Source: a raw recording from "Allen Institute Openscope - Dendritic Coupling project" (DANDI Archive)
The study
Awake, head-fixed mice, free to run on a wheel, watch a screen while a dual-beam two-photon mesoscope records two depths of a visual cortical area at once. The project asks whether coupling between apical dendrites and cell bodies depends on how well visual input matches predictions.

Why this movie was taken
It is one recording of many, not chosen for what it shows. Male mouse 661749 (Cux2-CreERT2;Camk2a-tTA;Ai93, 93 days old), posteromedial visual area; layer 2/3 pyramidal neurons express GCaMP6f (brighter when calcium rises with activity). Left: nominal depth 55 µm, aimed at apical dendrites, perhaps with upper somata. Right: 155 µm, aimed at cell bodies. A bright cell can ghost at the same spot in the other panel. Blank screen 0-9.9 s, then regular Gabor sequences without violations to 50.1 s: four 0.3 s images then 0.3 s blank, every 1.5 s. Mean running speed was 12-23 cm/s until 12.5 s, 1 cm/s to 15 s, then 0. Recorded at 9.5 Hz, 3 raw frames averaged per frame (about 0.31 s), so single images are barely resolved. Motion-corrected and denoised by the authors; contrast fixed separately per panel; scale not recorded. The clip is a short excerpt.

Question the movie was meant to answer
Does fluorescence at either depth change with the visual stimulus or running, and if so where and when?

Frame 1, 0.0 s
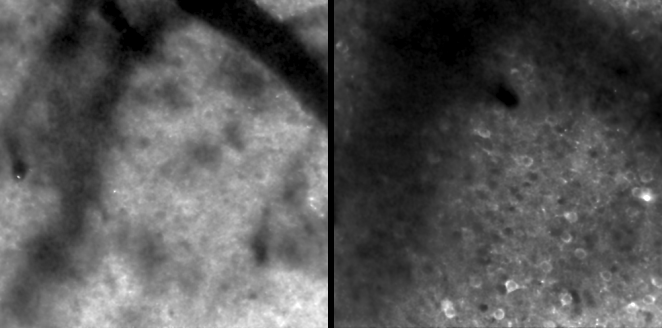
The upper layers of the posteromedial visual area are active in a running mouse facing a blank screen, so any firing now reflects locomotion, arousal and internal input more than image content. Layer 2/3 pyramidal neurons collect largely feedforward and local input near their cell bodies, while their apical tufts, up in layer 1, receive much of the feedback from other areas. Spikes and dendritic events let calcium in, and GCaMP6f brightens, then fades over hundreds of milliseconds. Regular Gabor sequences will soon test whether either compartment follows the stimulus, and the mouse's later stop whether it follows running.

At the shallow depth, tightly interwoven fine processes merge into a diffuse glow with scattered bright points; large surface vessels stay dark because blood carries no indicator, and they probably shade the dim tissue below. At the deeper level, cell bodies appear as rings because GCaMP6f is largely kept out of the nucleus. A few somata are much brighter, which could mean recent firing or simply high expression or resting calcium; one frame cannot tell. The brightest, near the lateral edge of the field, coincides with bright spots in the shallow plane, so those may be its ghost rather than active dendrites.

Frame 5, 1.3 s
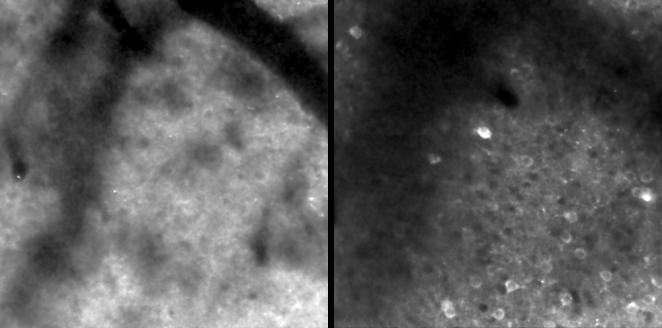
Individual layer 2/3 neurons fire one after another on top of a small population-wide rise, with the mouse running and no image on screen. A soma in the shaded tissue begins to brighten at 0.3 s, stays bright through 0.6-0.9 s and is fading by 1.3 s: a full calcium transient, probably a short burst of spikes followed by calcium clearance and indicator unbinding. As it fades, a soma at the margin of the well-lit tissue, near the dark vessel, flares within a single frame, far more strongly, which suggests more spikes, though brightness cannot be compared between cells as spike counts. Another soma in the far corner, and more weakly one deeper in the field, also brighten by then.

The neuropil at both depths climbs by about 4% between 0 and 1.3 s. It pools many unresolved dendrites and axons, so it probably reports weak activity spread over many cells. With no image, internal or locomotor drive is likely, but steady running gives no contrast to test that. No single shallow process stands out with the somatic events. The lateral-edge soma stays bright throughout, favouring high expression or resting calcium over one recent burst.

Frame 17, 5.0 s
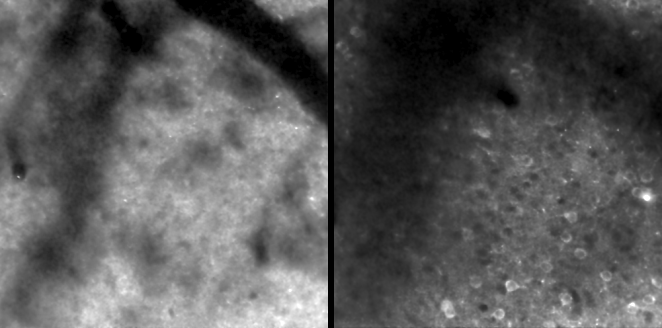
Cell-body activity remains sparse and staggered while the mouse runs before a blank screen, and the population as a whole quietens at the end. The margin soma near the dark vessel loses most of its signal by 2.2 s and then decays slowly, as expected when firing slows, calcium is pumped out and GCaMP6f releases it. The soma in the shaded tissue flares again at 3.2 s and has faded by 3.8 s. The far-corner soma, dimmer since its first event, is strongly bright again at 3.8-4.1 s, alongside a ring-shaped soma deep in the field; a neighbour of that soma peaks at 4.4 s. All three are dimmer by 5.0 s.

The neuropil at both depths stays a few percent raised until about 4.4 s and falls from then to 5.0 s, so many unresolved processes probably calm down together with these cells. Repeated events without images point to ongoing internal or locomotor drive; running continues, so it did not simply switch off. In the shallow neuropil one point fades and another nearby appears by 3.8 s, perhaps local calcium in dendrites or axons. The lateral-edge soma stays bright.

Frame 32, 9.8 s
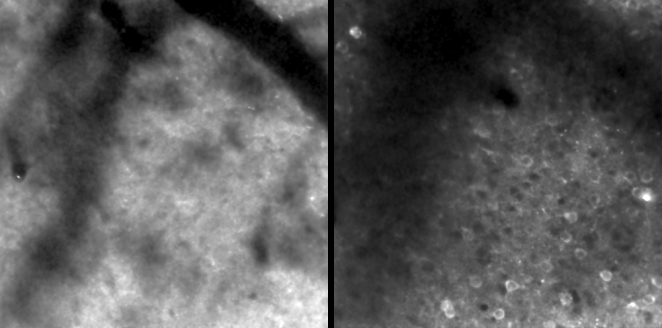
Layer 2/3 neurons keep firing sparsely and at different times through the end of the blank period, setting the baseline for the Gabors. The strongest event is in a soma deep in the field: dim at 6.6 s, it is intensely bright at 7.2-7.6 s, and by 8.2 s most of the signal is gone and its dark nucleus is visible again. That probably reflects a spike burst followed by calcium clearance; the filled nucleus at the peak is more likely display saturation and out-of-focus cytoplasmic light than indicator entry. A ring-shaped neighbour brightens briefly at 7.9 s, and two other somata, one of them angular, at 8.2 s.

A soma in the corner beyond the shaded tissue is bright at 6.6-7.6 s, dim at 8.2-8.8 s, and already rising again at 9.5 s, before the first image; the deep soma also begins to rise then. These last rises therefore probably started spontaneously.

The neuropil at both depths stays near its lowest level from 5.7 to 9.1 s although the mouse is still running, so running alone does not keep it raised. It begins to lift at 9.5-9.8 s, by about 2%; the last of these frames already includes the first image.

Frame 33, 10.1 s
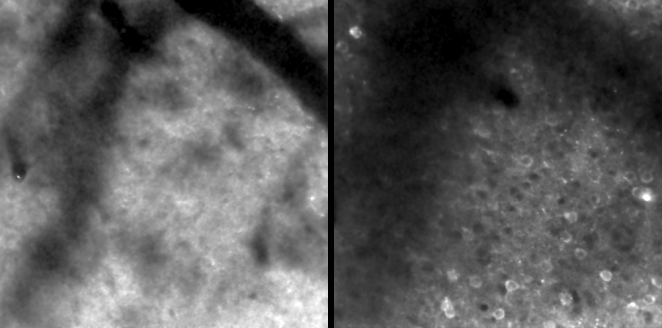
The population becomes more active as the first Gabor sequence begins at about 9.9 s, with the mouse still running. The neuropil at both depths is about 5% above its late-blank level at 10.1 s, having been about 2% above it at 9.8 s. It pools unresolved dendrites and axons, so calcium is probably rising in many of them at once. On top of this, a soma at the margin of the shaded tissue, indistinguishable from its surroundings at 9.8 s, stands out clearly by 10.1 s, while the ring-shaped soma beside it barely changes. It looks filled rather than ringed, probably because the focal plane grazes the cytoplasm above or below its nucleus.

Visual latencies of under 0.1 s and GCaMP6f's fast rise make an onset response possible, and the shared timing across both depths supports it. But some cells and the neuropil had begun to lift in the frame before the onset, so a change in arousal or running close to that moment could contribute. Repeats at the 1.5 s sequence interval would support a visual drive. The mouse has not stopped, so a stop cannot explain the change.

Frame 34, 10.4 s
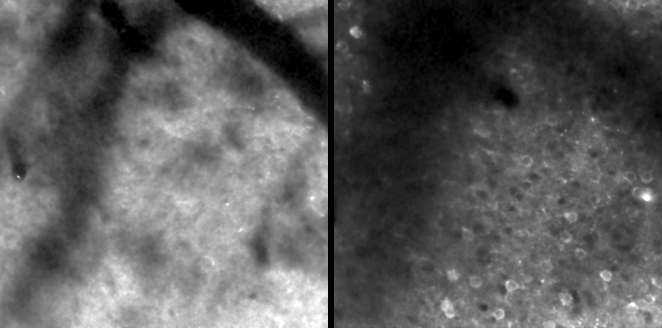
The upper layers and the cell-body layer brighten together about half a second into the first sequence. The neuropil at both depths has climbed from its late-blank level by about 8% in the shallow plane and 7% in the deep one, the steepest broad rise so far. The rise spreads over most of the field but is uneven, so it is not simply a change in overall brightness; it probably sums calcium in many dendrites and axons. Layer 1 tufts and layer 2/3 cell bodies are thus both recruited.

Within it, two shallow points absent at 10.1 s stand out at 10.4 s, a short distance apart. They are probably local calcium rises in dendritic segments or spines, or in boutons of labelled axons. No soma brightens at the matching spots in the deeper plane, which argues against ghosts. Whether the two share one branch cannot be seen.

At the deeper level, a faint soma in the shaded tissue brightens, and a small point near the upper edge of the well-lit tissue, probably a process, does too. The soma that rose at sequence onset stays bright, consistent with calcium and GCaMP6f lagging behind spikes. The timing fits image drive in a running animal, but one onset cannot exclude an arousal change.

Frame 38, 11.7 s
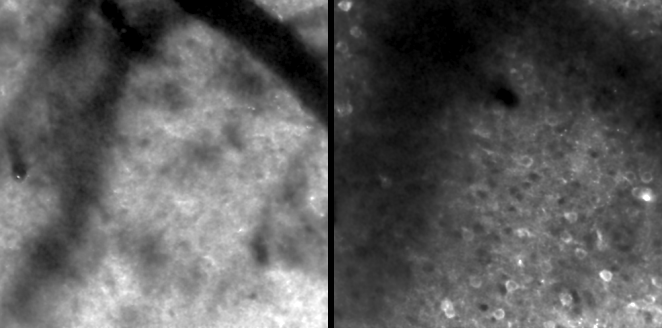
Layer 2/3 activity stays high into the second Gabor sequence, which begins at about 11.4 s, but different cells carry it. The neuropil at both depths dips to about 5% above its blank level at 11.0 s and is back to about 7% at 11.7 s. The soma that rose at the first onset fades from 10.7 s and is only weakly raised by 11.7 s, so it does not simply follow sequence onset. In the far corner another soma becomes intensely bright at 10.7 s and stays so, suggesting sustained spiking.

At 11.7 s a compact spot, an irregular patch and an elongated streak brighten deep in the field. The streak is probably a process or the edge of a soma. The patch had already brightened at 10.7 s, during the first sequence, and then partly dimmed; the spot and streak were inconspicuous then. A ring-shaped soma nearby dims at 11.0 s and rises again at 11.3 s, a frame that spans the second onset, so images may or may not have started its rise.

The shared timing could be visual drive in a running mouse, with each cell answering some sequences and not others, but coincident bursts remain possible. In the shallow plane a few points outlast the first sequence while the neuropil remains raised.

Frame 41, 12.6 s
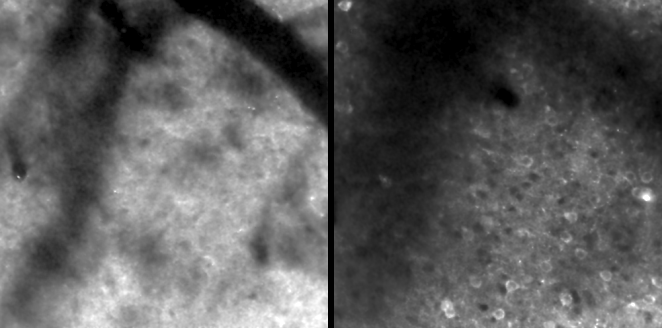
The raised population state lasts through the second sequence even though its most conspicuous cells quieten one by one. The neuropil stays 6-8% above its blank level at both depths to 12.6 s, so weak activity probably continues in many unresolved processes. Meanwhile the bright ring-shaped soma loses much of its signal by 12.0 s, and its dark nucleus is clear again. The compact spot and the streak shrink and dim over the same period, while the irregular patch peaks at 12.0 s and then fades, and the far-corner soma dims from 12.3 s. These staggered declines suggest that spiking slowed at different moments in separate cells or processes, with calcium then being cleared.

The ring-shaped soma's decline precedes the drop in running near 12.5 s, so stopping did not trigger it; the later ones cannot be separated from slowing, because speed is known only as averages. A response to the first image or two in some cells, within a longer rise across the population, could produce this pattern.

In the shallow plane, one isolated point appears by 12.3 s, probably a local dendritic or axonal calcium signal, and the two points from the first sequence are still visible.

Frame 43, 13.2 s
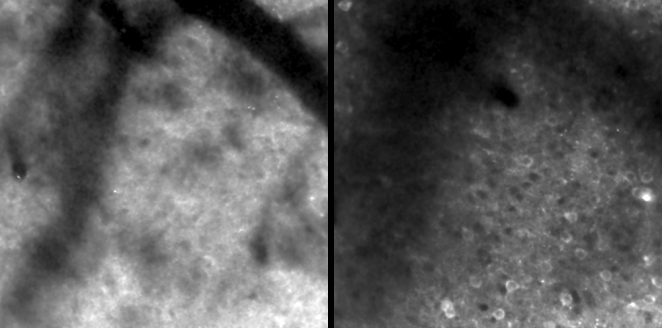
The population-wide rise collapses by about half as the mouse stops, although a third Gabor sequence begins at about 12.9 s. Between 12.6 and 13.2 s the neuropil falls from 8% to about 5% above its blank level in the shallow plane and from 6% to 2.5% at depth. Less drive to many cells at once, with calcium then cleared within a few hundred milliseconds, would produce this. In V1, locomotion raises excitatory responses during visual stimulation and has little effect in darkness (PMC5030095), so the loss of running-linked gain is a reasonable explanation. Adaptation to the repeated images could also contribute, and brain movement on stopping is not excluded, although no sideways shift accompanies the fall.

One structure runs against this trend. A compact spot below the persistently bright lateral-edge soma is absent at 12.9 s and clear by 13.2 s, probably part of a soma or a dendrite cut by the focal plane, filling with calcium after a few spikes. Nothing brightens at the matching place in the shallow plane, which argues against a ghost. The soma in the shaded tissue weakens by 13.2 s. Sequence onset and the end of running nearly coincide, so neither can be credited with the spot's rise.

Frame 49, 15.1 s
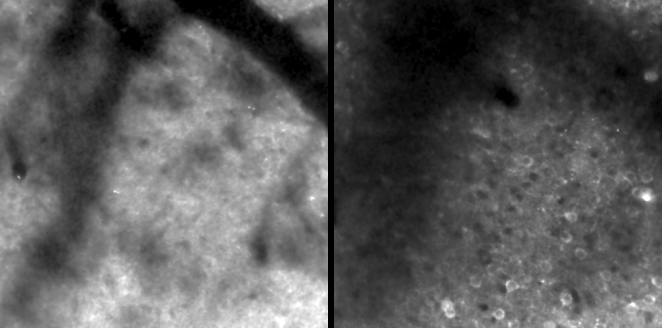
With the mouse nearly still, the population settles at a lower level that partly recovers around the fourth sequence, and one neuron starts to fire with it. The neuropil reaches a low at 13.6-13.9 s, then climbs again by 14.8-15.1 s to about 5% above its blank level at both depths, still short of the shallow level reached during running. The fourth sequence began at about 14.4 s, so images may contribute, though the climb starts around 14.2 s.

In the shaded tissue near the lateral edge, a soma that was dark until then begins to rise at 14.5 s, just after this onset, and is at its brightest at 14.8-15.1 s. That timing suggests a visual response, but a single event cannot exclude spontaneous firing. A surface vessel lies above this soma in the shallow plane, so the tissue directly overhead cannot be read.

The compact structure below the lateral-edge soma peaks at 13.6 s, weakens by 13.9 s and is almost lost after 14.5 s, a transient that probably followed a short burst and ended with calcium clearance. It does not return in the fourth sequence, so it does not reliably follow sequence onset. A small point amid the well-lit somata brightens at 13.9-14.5 s and then fades, probably in a process.

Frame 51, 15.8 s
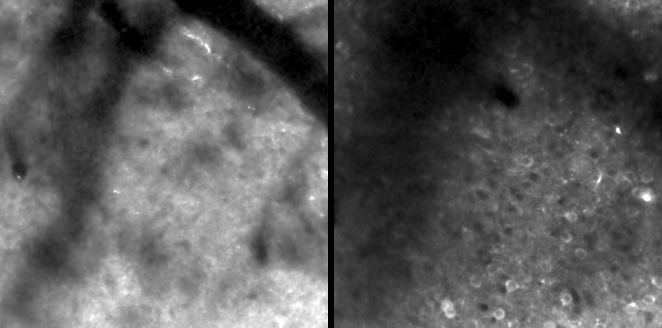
The upper layers now produce their first clear branch-scale calcium event, with the mouse stationary. Beside the large surface vessel, a long curved process and two shorter segments nearby are only faintly visible at 15.1 s, stand out by 15.4 s and are brighter still at 15.8 s. Their length, beaded outline and shared timing suggest apical tuft branches, perhaps of one neuron, filled with calcium by back-propagating spikes or a dendritic spike; the movie cannot tell which. Nothing brightens at the matching place at depth, so a ghost is unlikely, and the parent soma is not identified. The broad neuropil dips slightly over the same frames, so this is not part of a general rise in activity.

At the cell-body depth, a compact spot and a thin streak, probably dendrites cut by the focal plane, brighten over the same interval. A shallow point coincides with the spot and may be its ghost. The shaded-tissue soma fades from 15.4 s.

The dendritic rise grows late in the fourth sequence and continues into its blank, so visual drive remains possible but unproven.

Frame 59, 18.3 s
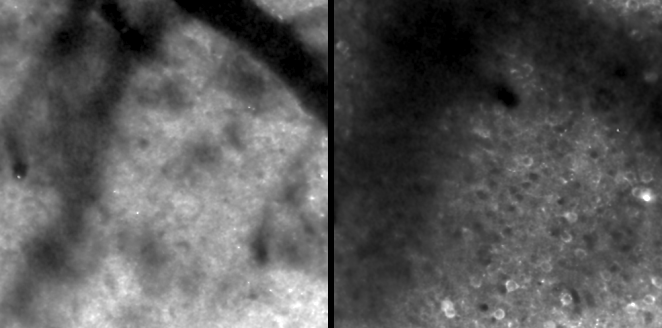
The apical branches beside the vessel return to rest together, ending their calcium event as a single transient of about a second. The long process is still bright at 16.1 s while the two shorter segments are already dimming, and by 16.7 s all three have nearly sunk back into the neuropil. The dendritic or back-propagating spikes have probably stopped, with calcium then pumped out; the thinner or less loaded segments may clear sooner.

The branches stay dim at 17.0-17.3 s, the same phase of the fifth sequence at which they lit up in the fourth, which weakens the case that they follow the images. The mouse was stationary throughout, so running did not end the event.

At the cell-body depth, the streak is nearly gone by 16.7 s, while the compact spot declines more slowly to a faint remnant at 18.3 s. Its matching shallow point dims as well, consistent with a ghost. A new shallow point, present by 17.0 s, persists, probably a local dendritic or axonal signal.

The neuropil at both depths and the shaded lateral soma rise slightly at 16.4 s, after the fifth onset (about 15.9 s), but both only decline after the sixth (about 17.4 s), so neither answers every sequence.

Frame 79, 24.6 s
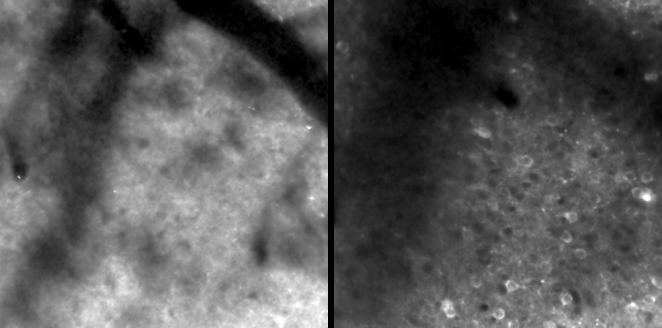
One neuron now seems to answer some of the image sequences, while the stationary population slowly quietens. The shaded soma near the lateral edge flares at 20.8 s, fades by 23.0 s, and flares again at 23.6-24.0 s, each time within about half a second of a sequence onset (20.4 and 23.4 s), as it did in the fourth sequence. It skips the seventh and ninth, so any visual response is unreliable, perhaps because its drive often stays below spike threshold.

By 23.6 s a soma at the margin of the well-lit tissue, the one that flared at 1.3 s, and a nearby ring-shaped one are brightening modestly, and both are visible at 24.6 s; another soma, deep in the shade, is also visible then. The compact spot of the earlier branch event brightens weakly at 19.5-19.9 s with no sign of the shallow branches.

In the upper layers, the point that appeared by 17.0 s lasts to 19.2 s and fades by 20.5 s. A different, short segment beside the large vessel appears by 23.6 s and persists to 24.6 s, probably a local dendritic or axonal signal. The neuropil at both depths rises by about 2% around 19.9 and 22.4 s, then sinks to about 1% above its blank level by 24.6 s, a gradual decline during rest that could reflect lower arousal, adaptation or some bleaching.

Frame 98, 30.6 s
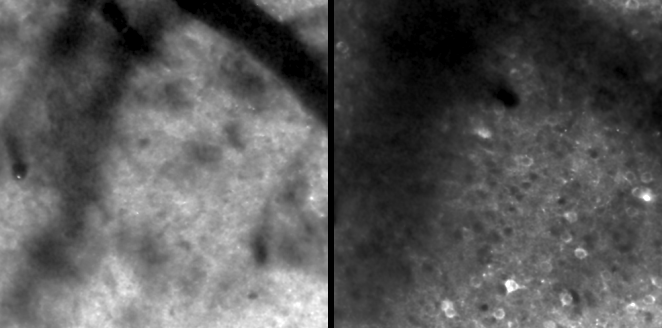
Several layer 2/3 somata calm down and then three fire again at about the same time, while the mouse stays still. The soma at the margin of the well-lit tissue peaks at 25.2 s, early in the eleventh sequence, fades by 26.5 s and stays dim to 30.3 s, as calcium is cleared after firing. The shaded lateral soma dwindles without a new flare. By 30.6 s the margin soma is bright again, and an angular pyramidal-shaped soma and a ring-shaped one, both deep in the field, brighten sharply, probably after spike bursts within the preceding half second. Fine points beside the angular soma also brighten, perhaps its dendrites or those of neighbours.

The margin soma thus peaked early in one sequence and rises late in another, the fourteenth, and it stayed dim through the twelfth and thirteenth, so any visual drive is not reliable across repeats.

In the upper layers, the short segment beside the vessel weakens by 27.7 s and is gone by 30.6 s. The neuropil at both depths is near its blank level at 29.6-29.9 s and about 2-3% higher at 30.6 s, so the three somata fire during a small population-wide upswing rather than alone. It follows no onset directly, since the fourteenth sequence began about a second earlier, so internal drive is likely.

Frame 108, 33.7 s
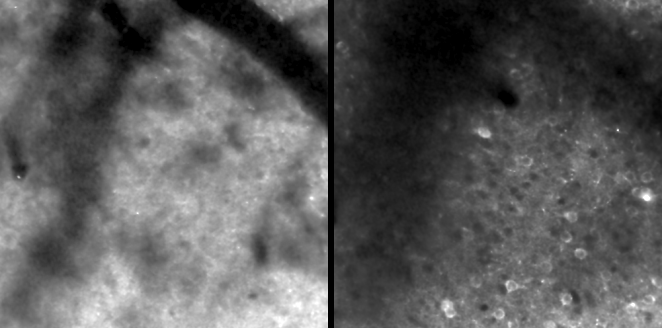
Apical branches beside the large surface vessel produce a second event, building from 32.1 s, clearest at 32.8 s, weaker by 33.1 s and gone by 33.7 s. It uses the same curved process and short segments that were active at 15.4 s, but more dimly, and one end of the long process barely responds, so the calcium rise is smaller or less extensive. At the cell-body depth, the streak and compact spot begin to brighten at 32.1 s and peak near 32.8 s; the streak then disappears while the spot lingers, much as before. This repeated pairing raises the possibility of one neuron's dendrites or of coactive cells, but no connection is visible.

The rise at both depths starts mostly before the sixteenth sequence (about 32.4 s), whereas the earlier event grew late in the fourth, so locking to the images looks less likely. Running cannot explain either, since the mouse is still.

The angular soma loses most of its signal by 31.2 s and the ring-shaped one fades from 31.2 s, probably as calcium clears. The margin soma dims, then flares at 33.7 s. The neuropil at both depths climbs by about 2-4% from 32.5 to 33.7 s, reaching its highest level since the mouse stopped in the shallow plane, so that flare comes during a broad rise in activity.

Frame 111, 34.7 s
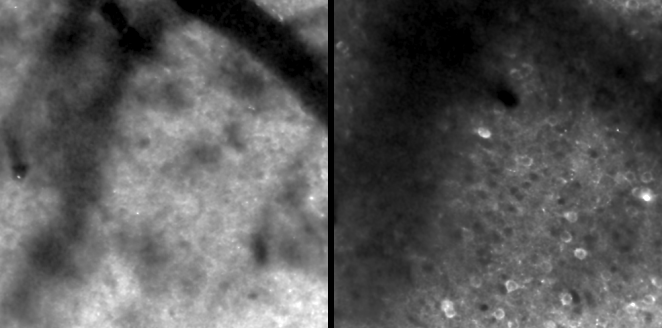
The soma at the margin of the well-lit tissue completes another calcium transient as a broad rise in the population subsides. Already bright at 33.7 s, it climbs further to 34.0 s, remains strong at 34.4 s and is clearly dimmer by 34.7 s. Probably a spike burst added calcium faster than the cell could remove it, then firing slowed and clearance took over. Its rise starts within the frame that spans the onset of the seventeenth sequence (about 33.9 s), so whether it began just before the images or with them cannot be resolved.

The neuropil at both depths peaks at 33.7-34.0 s and falls by about 3% by 34.7 s. It had been climbing for a second before the onset, which favours a spontaneous upswing over an image response.

Deeper in the field, a small structure beside a dark, unlabelled cell profile brightens at 34.0 s, weakens by 34.4 s and is almost lost by 34.7 s. It is probably part of a soma or a dendrite cut by the focal plane. This rise does coincide with sequence onset, but a single event cannot establish visual drive. In the shallow plane a faint point at nearly the same place as the margin soma brightens with it, and may be its ghost rather than an active dendrite.

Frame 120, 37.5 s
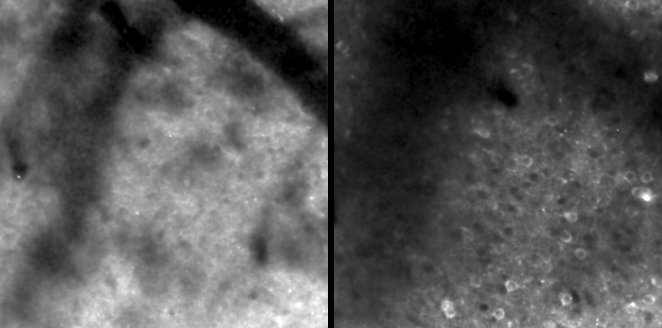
Two layer 2/3 neurons wind down while another becomes active with an image sequence in the stationary mouse. The soma at the margin of the well-lit tissue loses much of its remaining signal by 35.3 s and is near its dim resting level by 36.6 s. A ring-shaped soma deeper in the field, bright at 34.7 s, drops just as sharply by 35.3 s. Both probably stopped firing and are clearing calcium, and neither flares again in the next two sequences.

In the shaded tissue near the lateral edge, a soma barely visible at 35.3 s appears by 35.6 s, just after onset of the eighteenth sequence (about 35.4 s), peaks at 35.9 s and is still bright at 37.5 s. It is the cell that rose just after onset of the fourth, eighth and tenth sequences, so visual drive of this one neuron is now plausible, though it ignores most sequences. Outlasting a single brief transient, it probably keeps spiking; a small further rise follows the nineteenth onset (about 36.9 s).

The neuropil at both depths rises by about 2% at 35.6-35.9 s and then sinks close to its blank level by 37.5 s. The overlying vessel hides the shallow tissue directly above this soma.

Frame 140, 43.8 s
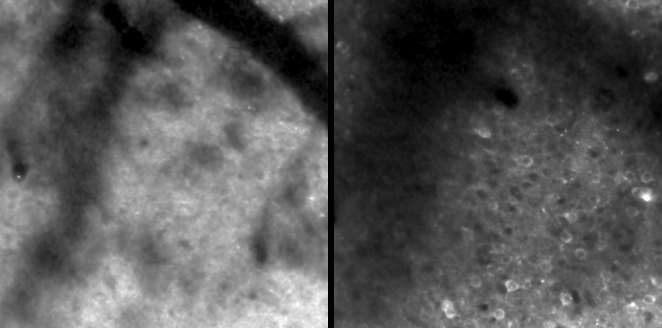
The apical branches beside the large vessel fire a third time, again together with the streak and compact spot at the cell-body depth. They begin to rise at 38.8 s, are brightest at 39.1-39.7 s, and by 40.7 s the branches and streak are nearly gone and only a faint spot remains, as calcium clears. Three pairings make chance less likely and fit dendrites of one neuron or of coactive cells, though no connection is visible. This rise follows the twentieth onset (about 38.4 s), but the earlier two started late in a sequence and before one, and most sequences evoke no such event, so reliable image-locking is unlikely.

The shaded lateral soma behaves differently. It has partly faded by 38.4 s, flares to its brightest yet at 38.8 s, fades to near rest by 41 s, and rises again at 43.2-43.5 s, just after the twenty-third onset (about 42.9 s). Several rises at this same phase suggest a real, intermittent response to the sequences. The margin soma also flares briefly at 43.2 s.

A separate beaded row near the vessel brightens at 42.5-42.9 s and weakens by 43.8 s. It is probably a dendrite or axon; with no comparable flare below, a ghost is unlikely. The neuropil at both depths stays near its blank level, with no broad change in the still mouse.

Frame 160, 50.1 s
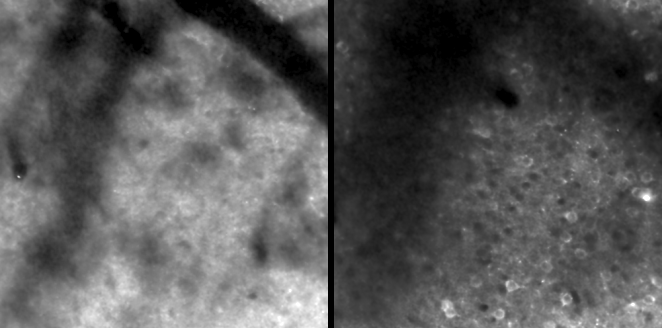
One soma again follows sequence onsets through the last Gabor sequences, while the rest of layer 2/3 fires sparsely. The shaded lateral soma rises from 44.8 s, just after the twenty-fourth onset (about 44.4 s), stays bright to 45.7 s, fades by 47.9 s and returns weakly at 49.8-50.1 s. During rest, all seven of its large rises began within about half a second of an onset, yet most of 24 sequences evoked none; that is most simply an intermittent visual response.

The margin soma is dim at 44.8 s, bright at 46.3-47.3 s, then near rest by 48.2 s, probably from repeated spikes followed by clearance. It is dim late in the twenty-seventh sequence (50.1 s).

A small point in the shade flares at 44.8-45.4 s and is back near its usual level by 46.0 s. It is the compact spot that accompanied the shallow branches; the streak joins weakly at 45.1 s, but the branches stay silent, so small events at depth need not reach them visibly.

In the upper layers, fine points near the large vessel stand out at 46.0-47.0 s, probably local dendritic or axonal calcium. The neuropil at both depths rises by about 2% at 47.6 s and falls again. Neither it nor most cells visibly follow the sequences at rest.

